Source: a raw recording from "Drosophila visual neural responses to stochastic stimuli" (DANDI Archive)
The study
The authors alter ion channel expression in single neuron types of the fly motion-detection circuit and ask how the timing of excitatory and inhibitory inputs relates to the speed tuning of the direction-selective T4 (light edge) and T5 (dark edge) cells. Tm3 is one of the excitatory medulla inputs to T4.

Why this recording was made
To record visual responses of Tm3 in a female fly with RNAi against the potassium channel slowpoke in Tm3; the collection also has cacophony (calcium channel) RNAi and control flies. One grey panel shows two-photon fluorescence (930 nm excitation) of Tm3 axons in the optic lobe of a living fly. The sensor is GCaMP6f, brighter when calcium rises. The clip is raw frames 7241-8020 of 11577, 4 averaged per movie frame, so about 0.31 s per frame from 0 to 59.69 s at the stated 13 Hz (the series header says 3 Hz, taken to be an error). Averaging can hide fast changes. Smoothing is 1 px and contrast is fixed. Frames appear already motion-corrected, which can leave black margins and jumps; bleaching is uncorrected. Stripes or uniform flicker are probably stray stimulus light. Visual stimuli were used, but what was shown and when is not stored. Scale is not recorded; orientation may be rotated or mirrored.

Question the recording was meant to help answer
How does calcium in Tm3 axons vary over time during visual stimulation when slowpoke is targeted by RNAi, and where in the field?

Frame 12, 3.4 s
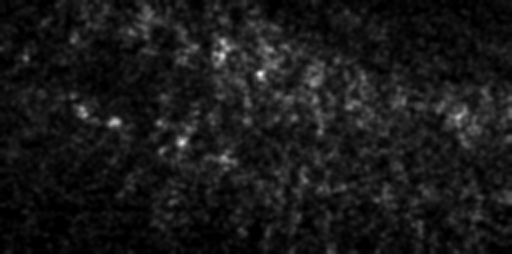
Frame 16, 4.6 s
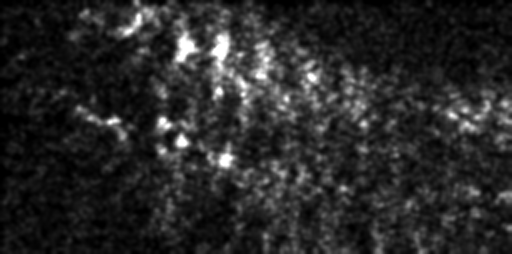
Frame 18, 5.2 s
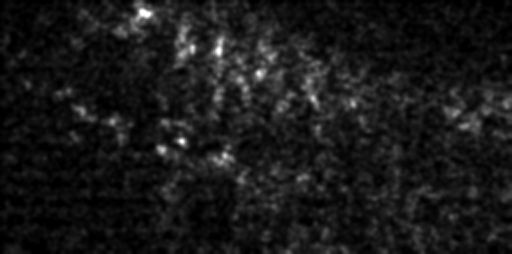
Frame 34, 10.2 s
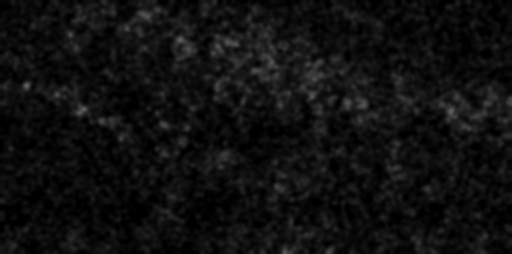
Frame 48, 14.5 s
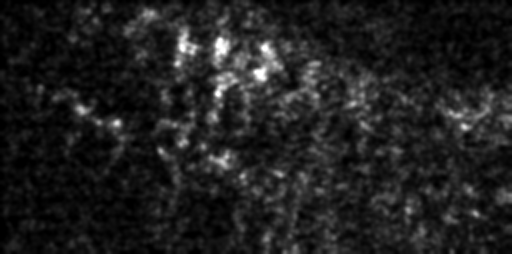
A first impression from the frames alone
The calcium rises are not irregular: they recur on a cycle of about 10 s, with roughly 5 s active and 5 s quiet. The summary calls the rises irregular, but the late responses fall near 4.7, 14.8, 24.9, 34.6, 44-45 and 54.6 s, about 10 s apart. Weaker earlier rises also line up: 2.8-3.1, 22.8, 32.3-33.2, 41.8 and 52.9 s, and again 21.5, 31.1-31.4 and 51.1-51.4 s. The quiet spells (16.6-21.2, 26.2-30.2, 36.6-41.2, 46.2-50.8 s and after 56.9 s) occupy the same part of each cycle. Seen: the event times. Inference: a repeated stimulus epoch of about 5 s followed by a pause. An intrinsic or arousal rhythm is possible but less likely at such a regular interval. This would supply the missing trial structure for measuring decay and amplitude.

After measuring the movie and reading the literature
Ten-second calcium cycle follows the visual stimulus
In five of six flies, including this one, the neurons are brighter during about 5 s of changing light than during the next 5 s or so of steady light, a 10 s timetable that stray stimulus light shows in the same images; one fly had the same light cycle but its calcium did not follow it.

Tm3 neurons carry light-increment signals to T4 motion detectors, so their calcium should follow the light the fly sees. The first reader proposed that the rises recur every 10 s because a stimulus epoch repeats. The timing is confirmed and the explanation is well supported, with one fly against. The full recording, the stimulus file and the source paper could not be examined, so the published timing is unverified.

The calcium of the bright terminals has autocorrelation peaks at 9.85, 20.0, 29.85, 40.0 and 49.85 s. After dark-region subtraction a 10 s sinusoid carries 45% of the variance, against 11% at the null's 95th percentile; image shifts have no such period.

The movie holds its own stimulus record. Faint horizontal bands of stray light appear for about 5 s in every 10 s. While they are present the dark-region light is steady; otherwise it fluctuates about 2.4 times more around the same mean. Calcium is higher in the fluctuating epoch in 11 of 11 adjacent comparisons.

All six movies show a 10 s cycle in the bands. Calcium follows it in five flies: this one, two other slowpoke flies (11/11 each), one cacophony fly (10/10) and the control (9/11). It does not in the second cacophony fly (3/11). That fly and a slowpoke fly were cut at the same raw frame and have nearly the same stray-light trace (r=0.85; circular shifts reach 0.26). The light sequence therefore belongs to the protocol, while the response depends on the fly. One fly per case cannot say whether cacophony loss, focus or health is responsible.

Seen: the period, the bands and their relation to calcium. Inferred: that steady light is grey, that fluctuating light is the stochastic stimulus named in the record, and that light drives the calcium. Four-frame averaging and a one-minute excerpt cannot create 5 s epochs, though averaging blurs the switches. Stray light leaks into the signal in other movies, where the dark mean is also higher in the fluctuating half; in this movie the means are equal. Seconds assume 13 Hz, which the decay times favour over 3 Hz.

In this fly the largest peaks follow the switch to steady light by 0.3-0.6 s, clearly in 4 of 6 cycles, but other responsive RNAi flies lack this.

The nearest opened papers record noise-driven calcium in Mi1 and noise- and flash-driven calcium in Tm9. What remains is a practical way to recover epoch times from stray light; the biology is an ordinary visual response.

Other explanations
1. Intrinsic or arousal rhythm: about 2%. For: amplitude varies by cycle; Cac 238 does not follow the light. Against: same period in five flies, locked to stray light.
2. Stray light itself makes the rise: about 2% for the main movie. For: bright and dark traces correlate 0.48-0.79, and the dark mean is higher in the fluctuating half in the other movies (8.0 vs 7.3, 6.8 vs 6.1, 18.7 vs 14.7, 7.6 vs 6.9), so leakage or neuropil signal contributes there. Against: main-movie means are equal (8.9 vs 9.0), the cycle survives subtraction, the rise is in puncta and axons, and Cac 238 with the same light as Slo 516 lacks the calcium cycle.
3. Motion, registration, averaging or excerpting: about 1%. Four-frame averaging (0.31 s) is far shorter than 10 s and cannot make 5 s on/off epochs; it does hide fast detail and blur switch times. Fast light flicker could alias with the scan, but would affect dark pixels too. A one-minute excerpt holds only six cycles; excerpts from raw frames 2173-7241 of other recordings agree.
4. High- versus low-contrast noise instead of noise versus steady light: about 10%; it changes the stimulus identity only.
5. Slowpoke loss creates the rhythm: about 1%; the cycle is also in Cac 322 (10/10) and the control (9/11).

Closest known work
Nearest opened: PMC13211874 (passages): Mi1, C2 and C3 calcium responses to ternary noise (20 Hz, 500 s sequence) used to extract filters. Same: noise-driven calcium in a sister T4 input. Different: cell, manipulation, no 5 s/5 s alternation in the passages read.
PMC8371135 (passages): Tm9, Tm4 and T5 calcium to ternary noise and to full-field flashes interleaved with grey (2 s and 4 s for Tm9). Same: epoch-locked responses. Different: cells and timing.
Not openable: PMC9474608 (source); PMC7003801 (guessed id, nothing claimed).
Left as new: only the recovery of this dataset's epoch times from stray light, a practical aid and not biology.

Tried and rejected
Against or inconclusive: Cac 238 calcium is above steady level in only 3/11 comparisons although its 10 s calcium power passes a null (0.19, p=0.0066), so that power is not counted as a repeat. In the main movie calcium lags the bands more (best r=-0.59 at about 1.85 s) than in Slo 516, Slo 372 and Cac 322 (r=-0.76 to -0.87 at about 0.6 s). Calcium shared by the two same-frame flies: raw r=0.03; high-pass r=0.21, reached by 0.5% of circular shifts, so weak. Identical noise in each cycle: mostly near-zero self-correlation; values of 0.38-0.48 at 50 s lag in three movies rest on about 33 frames and are undecided. Band onset within the raw-frame cycle of 130 is about 7-17 in four flies but about 31 in Cac 322, so recordings need not start at one stimulus moment. Threshold timing failed in the control; band power recovered its cycle. Some Slo 372 and Cac 322 onsets are distorted by black margins or thresholding. The shuffle null uses 2.15 s blocks, which is lenient for slow signals; epoch counts do not depend on it.

